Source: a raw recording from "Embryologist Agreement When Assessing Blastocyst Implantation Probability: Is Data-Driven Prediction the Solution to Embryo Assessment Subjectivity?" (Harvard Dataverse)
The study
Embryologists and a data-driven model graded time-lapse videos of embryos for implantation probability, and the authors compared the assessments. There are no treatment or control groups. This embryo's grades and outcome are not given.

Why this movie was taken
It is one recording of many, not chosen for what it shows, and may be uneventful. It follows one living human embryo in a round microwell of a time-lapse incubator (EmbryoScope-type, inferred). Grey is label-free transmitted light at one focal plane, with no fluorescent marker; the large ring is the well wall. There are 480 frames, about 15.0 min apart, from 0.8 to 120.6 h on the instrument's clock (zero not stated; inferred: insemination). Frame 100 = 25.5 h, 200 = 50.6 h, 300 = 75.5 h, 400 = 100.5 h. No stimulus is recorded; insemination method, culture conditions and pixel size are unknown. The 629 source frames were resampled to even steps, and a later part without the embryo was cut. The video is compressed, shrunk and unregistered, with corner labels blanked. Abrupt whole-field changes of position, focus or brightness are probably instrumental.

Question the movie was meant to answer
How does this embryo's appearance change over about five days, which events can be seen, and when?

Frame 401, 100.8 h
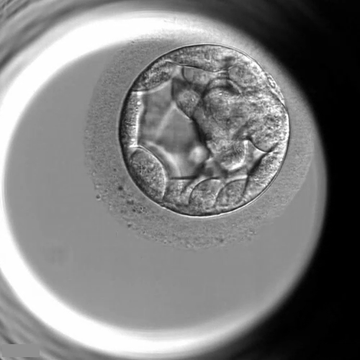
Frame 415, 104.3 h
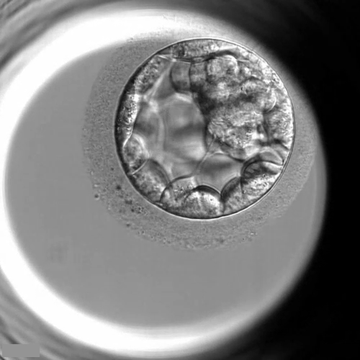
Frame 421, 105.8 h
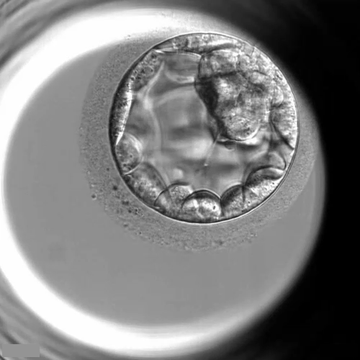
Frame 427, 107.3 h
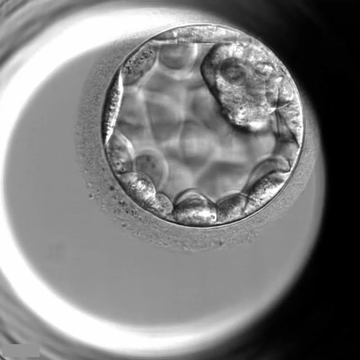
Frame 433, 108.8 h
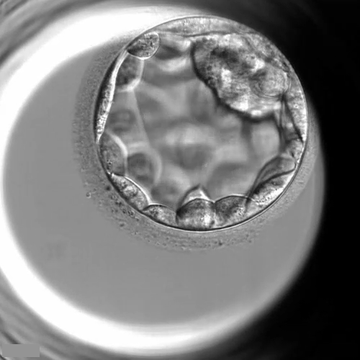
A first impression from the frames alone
Early wall-cell rounding or division coincides with fluid loss, but later divisions do not. Seen: the cavity narrows at 98.8 h as a bordering outer cell rounds up. The embryo then contracts at about 101.8–102.3 h, just after a wall cell is replaced by two outlines. Two clearer trophectoderm divisions, at 109.1–109.6 h and 111.6–111.8 h, occur while the blastocyst keeps widening. Established: work in mouse links mitotic rounding of trophectoderm to leakage at junctions and cavity collapse. Inference: seals in this human embryo may tolerate mitosis better as the epithelium matures and cells multiply. This would be opposite to simple tension-driven leakage, which should worsen as the wall stretches. Only two cases fall on each side, and one plane misses many divisions.

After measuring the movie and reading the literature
Embryo shrinks briefly; cell-division link not shown
A young human blastocyst lost about a tenth of its volume soon after two neighbouring wall cells appeared to divide, but only 1 of 8 visible division or rounding events was followed by such a loss, which is no more than chance would give, so a wall that seals better with age is not shown.

What fails comes first. Of eight visible wall-cell divisions or roundings in this embryo, one was followed by a clear drop in diameter and two had one nearby, no more than chance gives (P = 0.58 and 0.34; shifting the events in time agrees). Early and late events do not differ detectably: 1 of 3 against 0 of 5 followed by a drop (P = 0.375). The decisive tests, blind scoring across the deposit and permeability of the wall, could not be run. Scoring here was not fully blind.

What is seen is a real, short contraction. Diameter rises to about 173.5 px at 101.8 h, falls to 166.4 px at 102.3 h (about a tenth of the volume) and recovers within about 1-1.5 h. All measured directions shorten and the well stays still, so drift or rotation is unlikely, although some inner cells change plane. Two neighbouring wall cells appear to have divided by 101.3 h, but growth continued for 30 minutes before shrinkage.

The 98.8 h case is undecided. A wall cell swells into the cavity, and a rounded cell could narrow the cavity in one plane without fluid loss. Width does not fall; vertical chords do, starting a frame earlier, but there the tracked edge jumps between zona, extruded material and embryo.

Other events cut both ways. An early bottom-cell division at about 100.5 h occurs during growth. Four events between 108 and 112 h also occur during growth, as the reader said. At 116.3 h, beyond the reader's window, diameter drops about 1.4% (about 4% of volume) as a wall cell thickens, just before it becomes two outlines. That late loss is smaller than the early one, which favours the reader; its presence does not.

In two other expanding embryos contractions recur: about 11% in young UHIK_628, and about 16% twice late in QJED_1109's expansion. Divisions were not systematically scored there.

The best explanation is an ordinary weak contraction with divisions in the background (about 70%, inference). Division-triggered leakage at any age stays possible (about 17%), because one plane misses most divisions and eight events give little power. Escape of fluid, its route and its cause are untested. The nearest paper opened, PMC6334947, already links wall-cell density to contraction; a review calls the mechanism unclear. The mouse claim is remembered, not verified. The source paper was not available; its record is silent.

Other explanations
(a) Division triggers leakage at any age: for, both clear drops (fr 406-407, fr 463) lie near dividing cells; against, 2 of 8 in the window, P = 0.34, and at fr 463 the drop precedes separation. About 17%.
(b) Sealing against mitosis improves with age: for, 1/3 early v 0/5 late events followed by a drop and a smaller late loss; against, P = 0.375, an early division without a drop (fr 399), a late drop beside a division, and large late contractions in QJED_1109. About 8%.
(c) Contraction makes wall cells look round, reversing the order: for, cells look thicker after contraction in UHIK_628, and possible at fr 463; against, at fr 403 outlines changed two frames before. Compatible with the best explanation.
(d) Artefact or projection: about 5% for fr 405-407. Well wall moved <0.5 px and all chord directions shrank, but inner cells do shift plane at 405-406. For fr 391-393 an edge-tracking artefact is likely.
(e) Escape through the zona at the left from fr 441 could explain the stall after fr 448.
(a), (b), (d) and the best explanation sum to 100%; (c) and (e) are variants.

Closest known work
Nearest opened: PMC6334947 (passages). Thawed human blastocysts; trophectoderm cells per area correlate negatively with 'contraction time' (r = -0.601; its Methods describe this as the number of contractions). Same: wall-cell number linked to contraction. Differs: no timing of single divisions. What would be left as new is only a division-to-contraction delay that changes with age, which is not established here.
PMC10546075 (passages): review of spontaneous collapse; mechanism unclear, junction or pump failure proposed; weak contraction <20% volume. No mitosis link in the passages read.
PMC6993166 (passages): contractions in human embryos, related to aneuploidy and slower development; reason unknown, weak tight junctions mentioned.
PMC13571819 (passages): lumen biophysics review; cites Chan et al. 2019 on blastocyst pressure and junctions, and a 2015 title on mitotic rounding and lumen growth.
PMC6912163 (searched inside): no match for mitosis, leak or collapse.
The mouse result that mitosis opens the trophectoderm (Chan et al. 2019) is recalled from memory, not found or opened.

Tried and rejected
First edge tracker with a wrong start centre gave a false deep dip; replaced. My earlier reading that fr 393 shows no outer loss was withdrawn after chord and overlay checks. Drift rejected for 405-407 from the lower well wall; after fr 423 that measure shifts too, probably from the growing embryo and its shading. Readings after fr 468 are weak (the fitted top is out of frame, already from about fr 460). Losses read at 449-453 (-1.4 to -2.0%) and 472-476 (-4.6 to -7.2%) were not assigned to divisions. In QJED_1109 a bulged cell beside the fr 533 dip did not split and was not counted. Tests that could not be run: blind division scoring across all 143 recordings, out-of-plane divisions, junction or dye permeability.

